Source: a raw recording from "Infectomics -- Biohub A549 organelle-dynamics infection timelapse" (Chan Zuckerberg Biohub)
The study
Live A549 human lung adenocarcinoma cells carrying a fluorescent organelle reporter are imaged in 3D over time on Mantis, a combined label-free and light-sheet microscope, uninfected or infected with Zika or dengue virus. With this marker, the listed conditions are uninfected control (12 fields, wells B1 and B4) and dengue virus at MOI 5 (12 fields, wells B2 and C4).

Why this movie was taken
It is one field of the uninfected control (no virus or vehicle added), for comparison with the dengue wells. Nobody chose it for what it shows, and it may be uneventful. Top: light-sheet fluorescence, green = TOMM20 (mitochondria). Magenta is the viral-sensor channel, but this well shows only background there, so its cells appear to lack the sensor. Bottom: label-free phase of the same field, one plane. 50 frames, 28 min apart, from 4.5 h to 27.37 h after the plate's other wells were infected (taking the archive's 'hours post perturbation' as the first frame). 0.189 µm per pixel. Fluorescence is a projection that may not span the cells' whole depth, shown at gamma 0.7 with fixed contrast; the brightest parts can saturate. Bleaching, drift and focus are uncorrected. Fields of one well may overlap.

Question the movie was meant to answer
How do the mitochondria and the shape, position and number of uninfected cells behave over about 23 h, as a baseline for infected wells?

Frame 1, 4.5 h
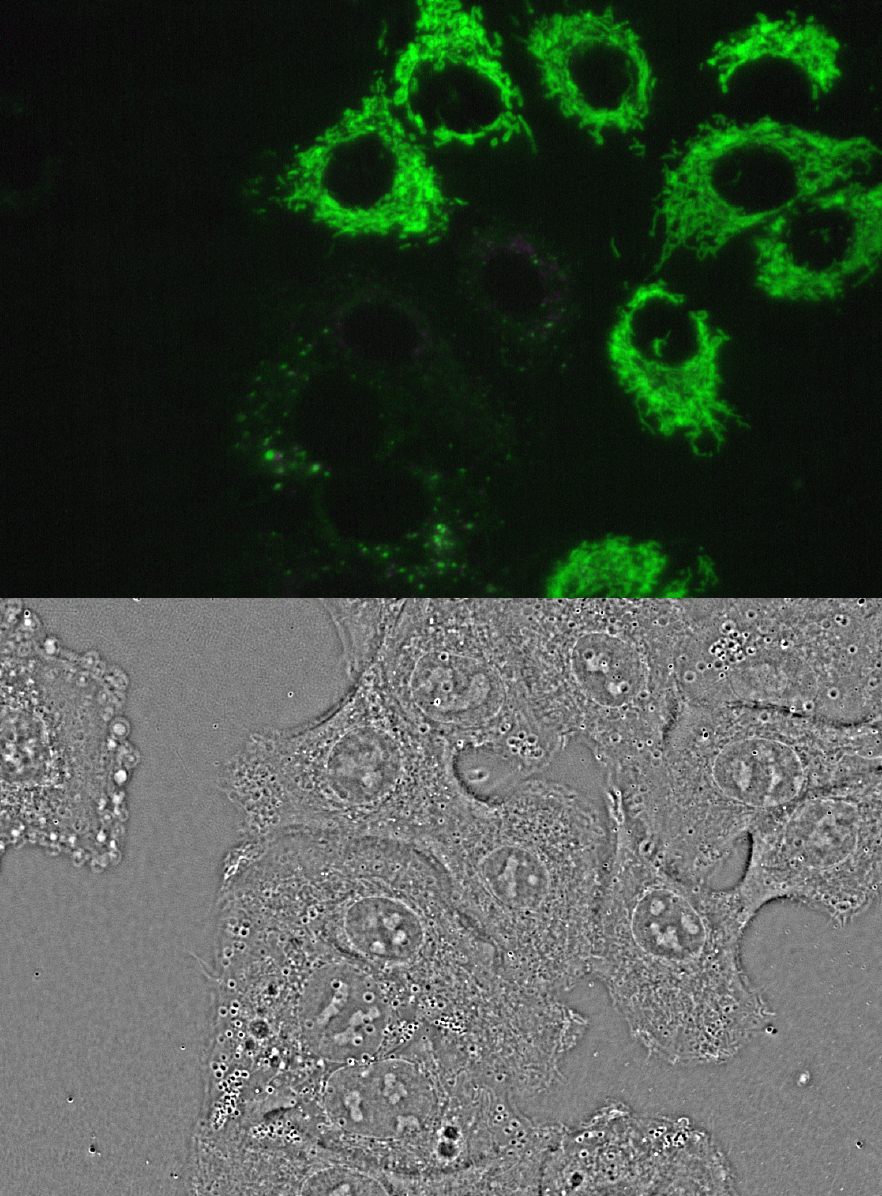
These are A549 cells, a lung carcinoma line that spreads flat, crawls, divides and forms loose epithelial islands. TOMM20 is a receptor of the outer-membrane complex that imports proteins into mitochondria, so the reporter shows where mitochondria are and how they are shaped, not how well they respire. That shape reflects a balance of fusion and fission, while motors on microtubules set position. Dengue is known from other work to alter mitochondrial dynamics; this uninfected field asks how much networks and cells change without virus.

At 4.5 h the cells are in interphase: they are spread, with intact nuclear outlines and prominent nucleoli, and none is rounded for mitosis. In the reporter-positive cells, dense mitochondria ring the nucleus and thin out toward the edges. The cell beside the central gap carries long, looping tubules, whereas some upper neighbours have shorter rods, so network shape already varies without infection.

Several cells in the left-hand group are well spread yet lack a labelled network. They probably do not express the reporter, and their scattered puncta, some showing in both channels, are probably autofluorescent lysosomes. Concave free edges suggest tension between adhesions. The isolated cell at far left is fringed with round blebs or vesicles, possibly a sign of retraction or stress, although its nucleus and body look intact.

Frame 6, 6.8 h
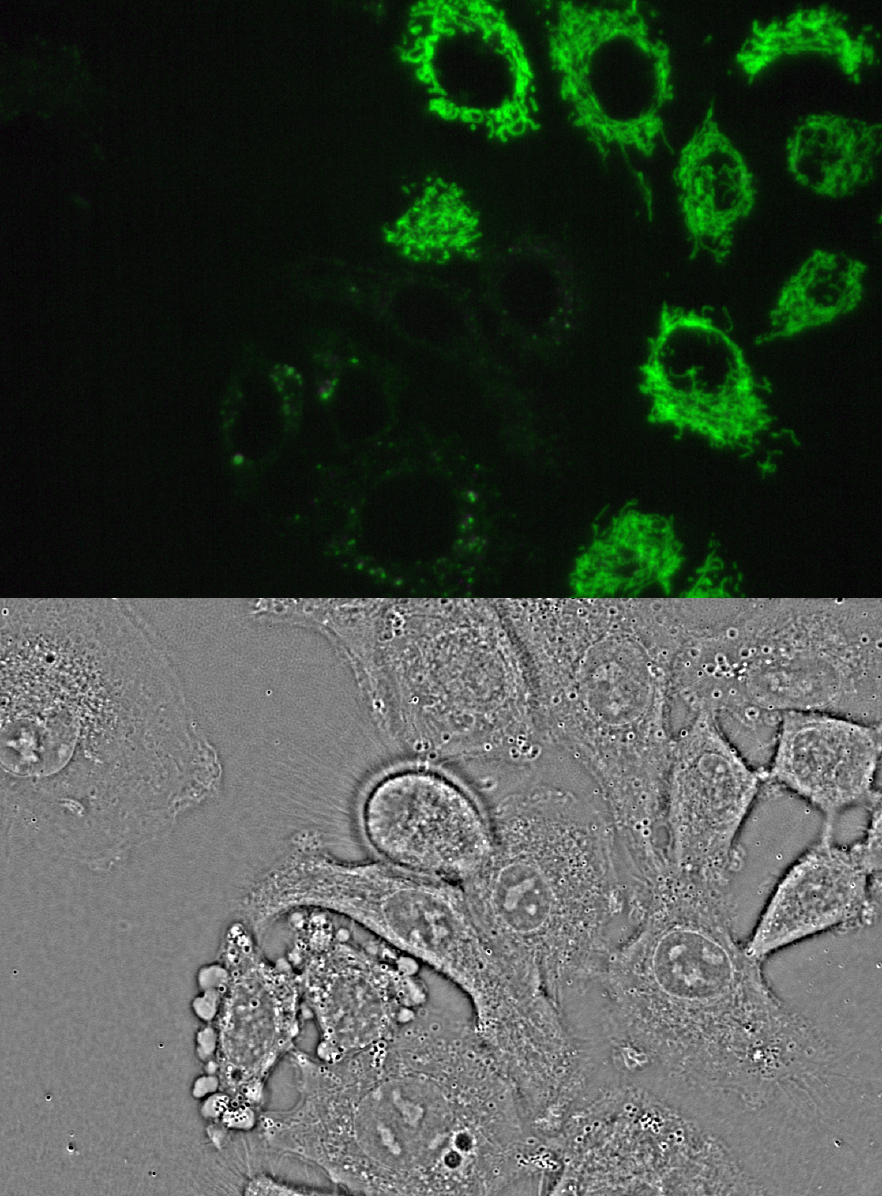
The culture is proliferating: three cells divide in about an hour and a fourth rounds up. Beside the right-hand gap, one TOMM20-positive cell rounds at 5.9 h, with its chromosomes already lined up as a plate, and is a pair by 6.4 h. Its larger neighbour is spread at 5.9 h, round at 6.4 h and two daughters by 6.8 h. Both daughters inherit mitochondria and already show filaments while still small and angular.

An unlabelled cell on the left also rounds, then becomes two blebbing bodies, each with its own puncta and dark nuclear zone. This looks like late division, when cortical contractility commonly drives blebbing, though death is not excluded. The fourth cell, now round with retraction fibres marking its former footprint, holds its mitochondria as short pieces spread over roughly two-thirds of its rounded body, much as the larger neighbour did when round. That fits the Drp1-driven fission known in mitosis [PMC8595210], and the denser signal mainly reflects the cell drawing into a smaller outline.

The far-left cell lost its blebs and spread a broad lamella, so my earlier suggestion of stress looks wrong; it may have been respreading after mitosis.

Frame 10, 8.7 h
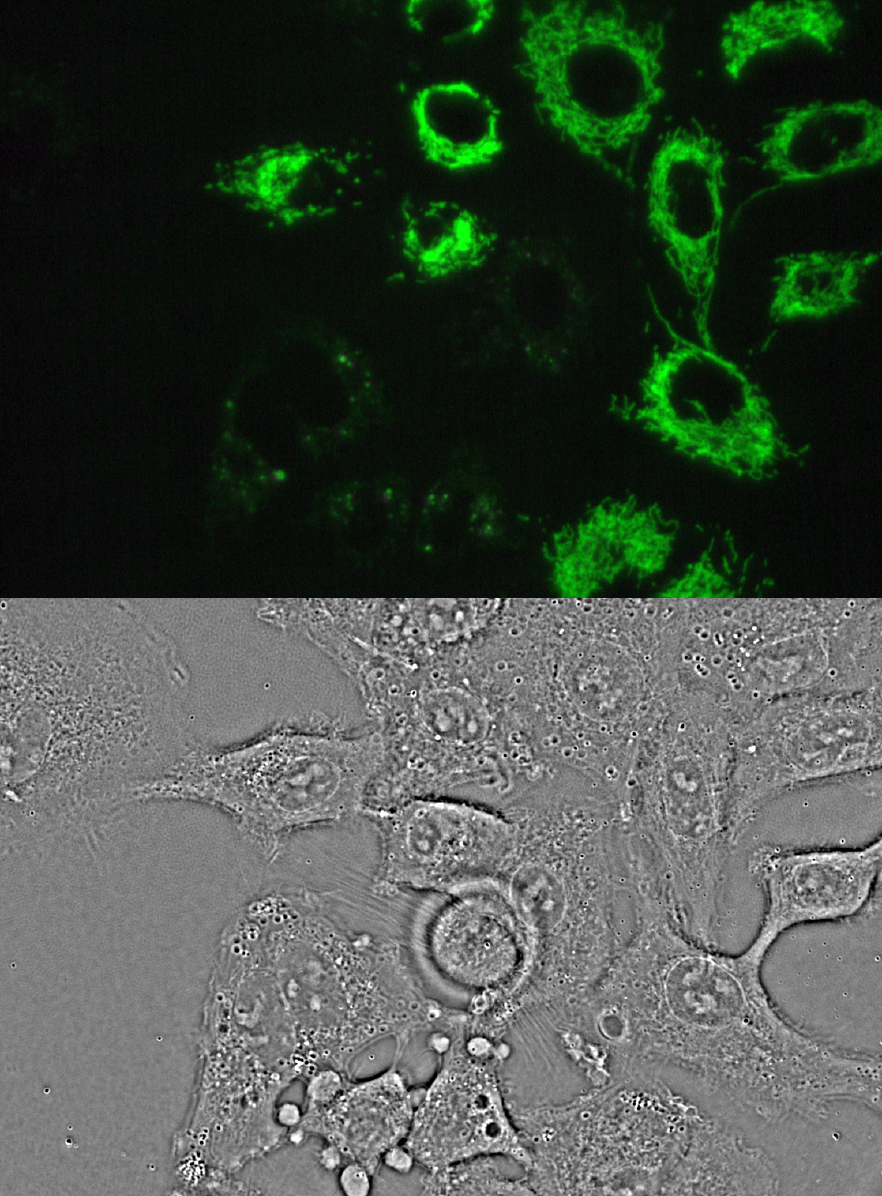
Division continues at a high rate: three more cells complete it and a fourth enters mitosis. The rounded TOMM20-positive cell is a pair by 7.3 h. One daughter then crawls into open space with its dense mitochondria ahead of the nucleus and short pieces trailing, while its sister stays put with a compact juxtanuclear mass. The upper neighbour goes from a spread cell to a round one at 7.3 h, its short mitochondrial pieces lying around a cleared centre that the spindle and chromosomes probably occupy, and to two daughters by 7.8 h; one, fully in view, rebuilds a tight perinuclear ring by 8.2 h. Such recovery fits renewed fusion and microtubule transport after mitosis.

The blebbing unlabelled pair flattens by 7.8 h with clear nucleoli, which settles my doubt: it was dividing, not dying. The large unlabelled cell below repeats the sequence, round at 8.2 h and two blebbing daughters at 8.7 h, with its dark droplets apparently passing to one. The arched unlabelled cell has now rounded on retraction fibres.

Among the earlier daughters, spreading accompanies longer tubules, including extended strands.

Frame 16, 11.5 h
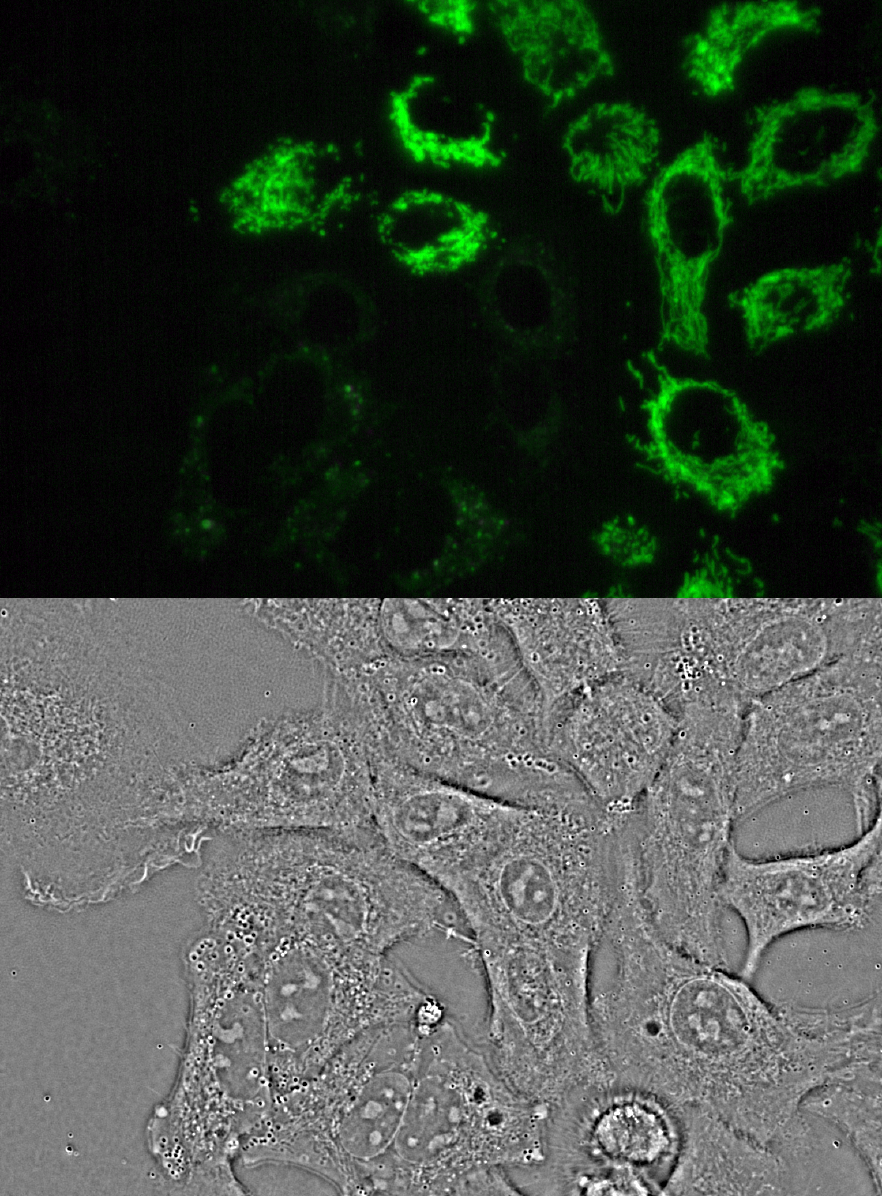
Proliferation continues: three more cells pass through mitosis, each rounding and dividing in roughly an hour or less. The unlabelled cell becomes two daughters by 9.2 h, which crawl apart and flatten by 10.1 h, one onto the left island and one against its neighbour. The large upper TOMM20-positive cell begins rounding at 10.6 h, is spherical at 11.0 h and two cells at 11.5 h. The lower labelled cell, round at 11.0 h, now appears as two rough-surfaced bodies, probably in late cytokinesis.

The large unlabelled pair born at 8.7 h loses its blebs and flattens, but unlike the other pairs these daughters do not part: their two nuclei lie pressed side by side from 10.1 h. They may be tightly joined sisters or a cell that failed to finish cytokinesis.

At 11.0 h both labelled spheres hold short mitochondria dispersed through the cytoplasm, yet by 11.5 h one upper daughter has long, radiating tubules, so tubules re-form quickly after division.

Among interphase cells, the elongated cell's thin mitochondrial strand thickens into a broad parallel bundle in its tail, probably tracking microtubules as that process widens. The far-left cell extends a ruffled lamella.

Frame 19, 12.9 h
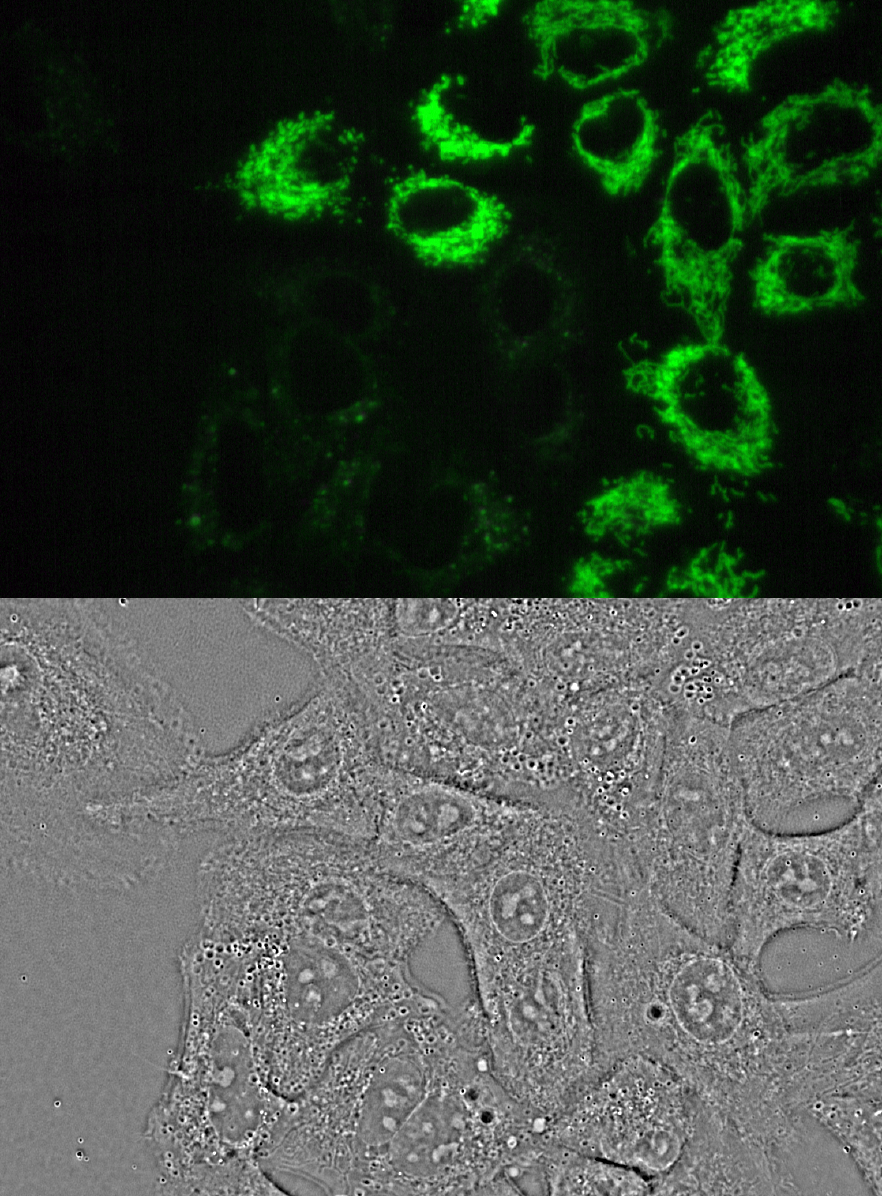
The field pauses in mitotic entry: I see no new rounding, and the last two divisions finish as their daughters return to interphase. The lower TOMM20-positive pair, still round at 11.5 h, has flattened by 12.0 h, confirming late cytokinesis. The daughter fully in view spreads its mitochondria from a small patch into a broad network of short tubules, and by 12.9 h it has a nucleus with clear nucleoli. TOMM20 signal that looks larger here probably reflects flattening into the imaged depth more than new mitochondria.

The upper daughter's radiating tubules become a perinuclear ring by 12.0 h, then gather more densely on one side of the nucleus, probably as the interphase nucleus expands and microtubules reorganise around the centrosome.

Interphase networks remodel too. The elongated cell's parallel tail bundle loosens into a curled mesh by 12.4 h, perhaps as tension along that process falls. Its right-hand neighbour broadens as the adjoining gaps shrink, and its elongated network rounds into a ring. The far-left cell's ruffles flatten by 12.0 h.

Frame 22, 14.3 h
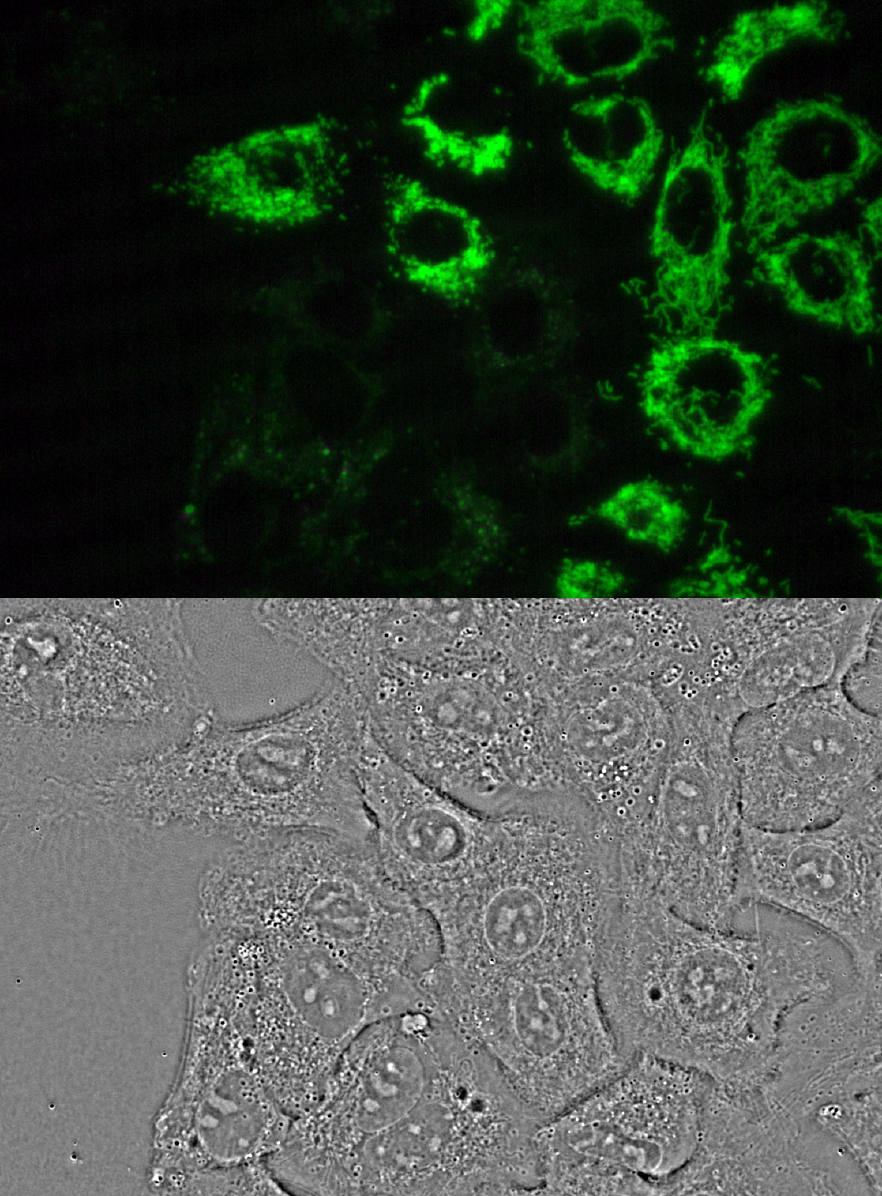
The culture stays largely in interphase, with no new rounding, and its main activity is now crawling and closing gaps. Both the gap between the left island and the unlabelled central pair and the gap between the two right-hand labelled cells narrow to near closure by about 13.8 h. The lower-right TOMM20-positive cell sends a ruffle into the remaining gap at 13.8 h, which spreads into a lobed lamella by 14.3 h, probably through actin-driven protrusion.

Mitochondria rearrange as the cells change shape. In that lower-right cell, the network elongates, then becomes a rounder ring, with tubules crossing above or below the nucleus. By 14.3 h its nuclear rim has blurred and its nucleoli look smaller, so the cell may be preparing for mitosis even while it spreads. The left pointed cell advances outward, its process broadening as mitochondria fill toward it, while a clear boundary opens behind it against its neighbour. The elongated cell's narrow mitochondrial tail becomes blunt and loosely curled, again fitting relaxed tension. Networks remain tubular or short-rod throughout, so uninfected cells relocate and reshape mitochondria within an hour without general fragmentation.

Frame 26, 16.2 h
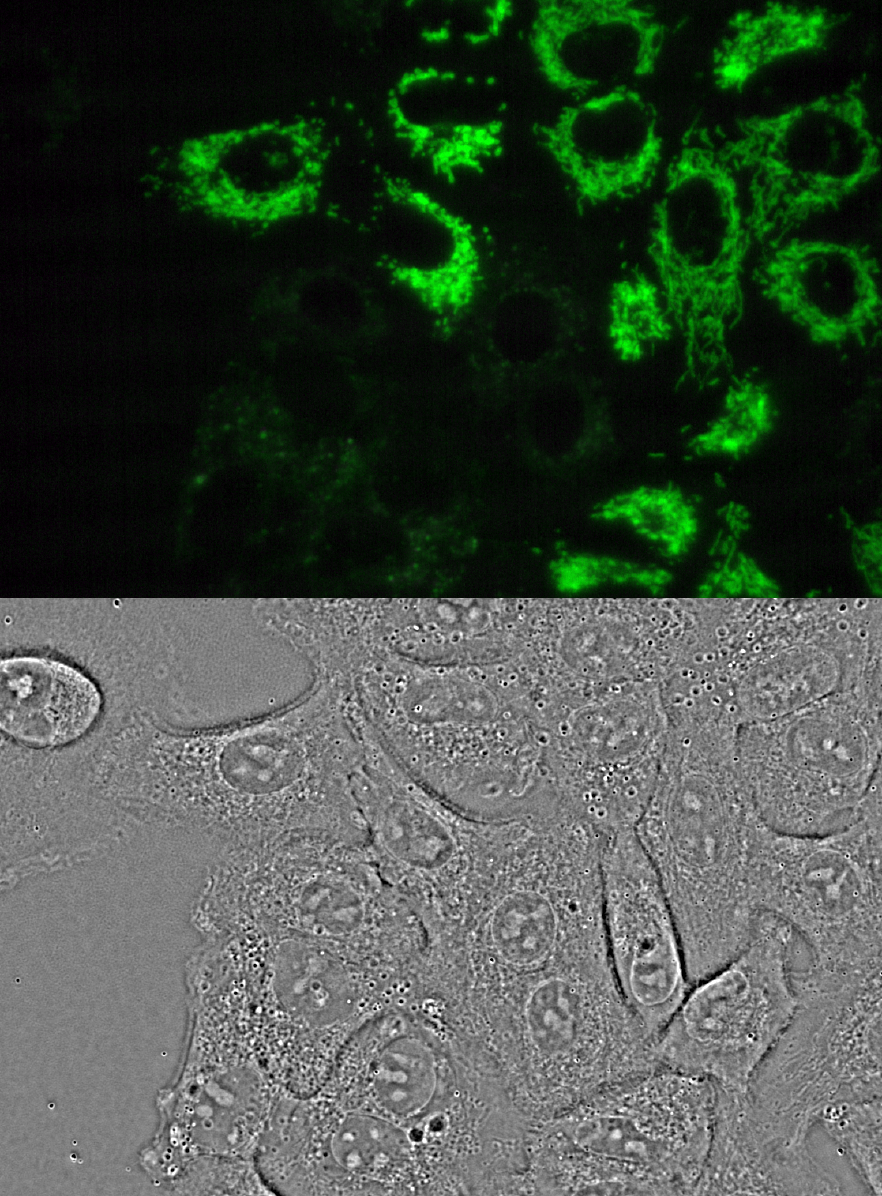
The pause in mitosis ends: the lower-right TOMM20-positive cell, spread with nucleoli at 14.3 h, is round at 14.8 h and two daughters by 15.2 h.

When round, the cell carries short, curved mitochondria dispersed around a slit-like clearing, probably where spindle and chromosomes exclude them. Both daughters inherit a share, whereas the single dark droplet passes to just one. By 15.7 h they gather their mitochondria into dense patches, and by 16.2 h nucleoli have returned. One daughter elongates into the gap between its neighbours; its sister respreads where it was. Neither has rebuilt a perinuclear ring.

The far-left cell also contracts by 14.8 h but stays undivided, with a nucleolus-like body still visible at 16.2 h. That argues against mitosis; it has probably detached partly, for reasons unclear.

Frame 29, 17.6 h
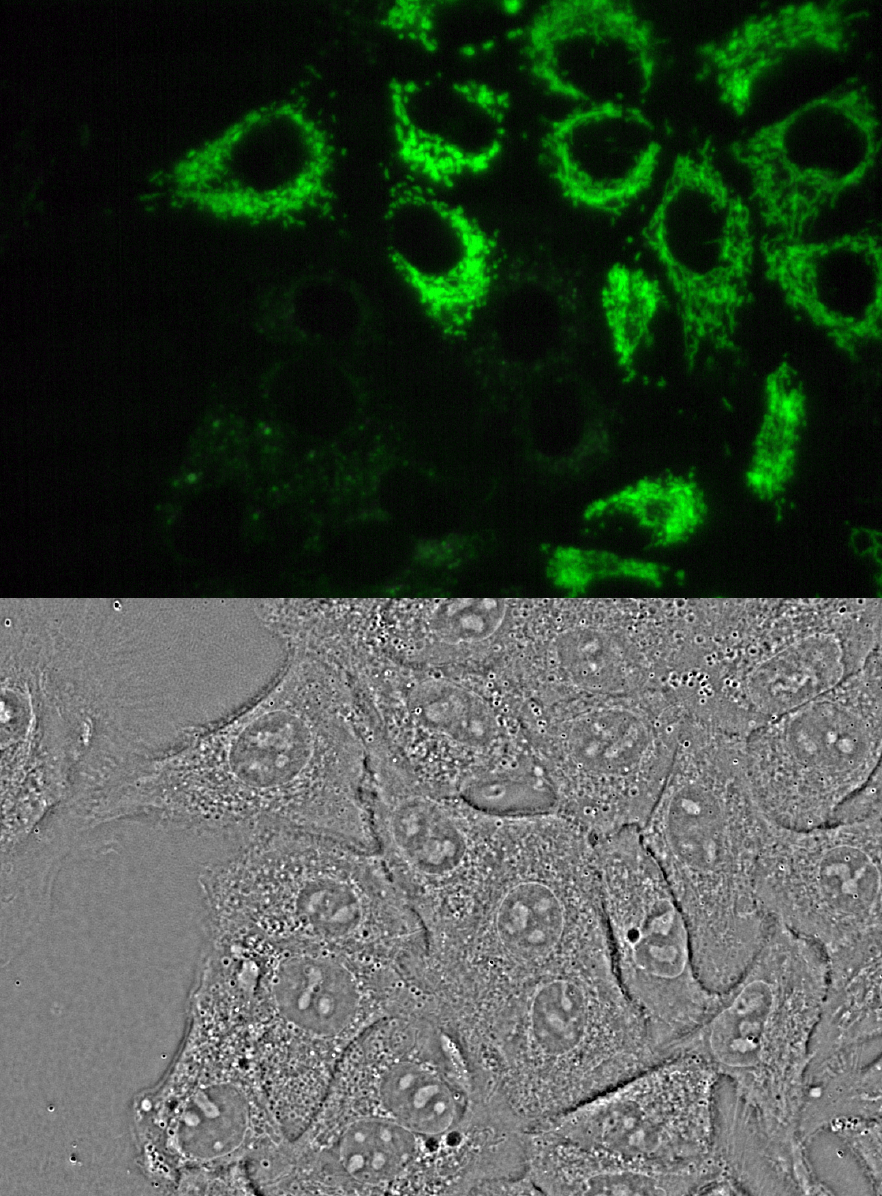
The field is almost entirely in interphase, and the two newest daughters are spreading and polarising. Both now have flat nuclei with clear nucleoli. The one in the gap between its neighbours broadens, while its sister lengthens as its mitochondria go from a compact patch to a long, dense block alongside the nucleus. Neither has a perinuclear ring more than two hours after division, whereas an earlier daughter rebuilt one within about an hour, so post-mitotic repositioning varies in uninfected cells, probably with cell shape and centrosome position.

An unlabelled cell at the right edge of the field pulls back on a fan of retraction fibres at 16.6 h and reaches over the bared ground again by 17.1 h. Most of it lies out of view, so mitosis and brief detachment are both possible.

The far-left cell stays round until 17.1 h, then respreads with a fibrous lamella by 17.6 h without dividing in view. This supports a reversible loss of spreading rather than mitosis or death, though the field edge cuts it off.

Elsewhere, the upper central cell's lopsided mitochondria redistribute into a more complete ring of short pieces as the curved boundary below it shrinks to a small pocket. The left pointed cell's network tapers into its outward process, again following cell shape.

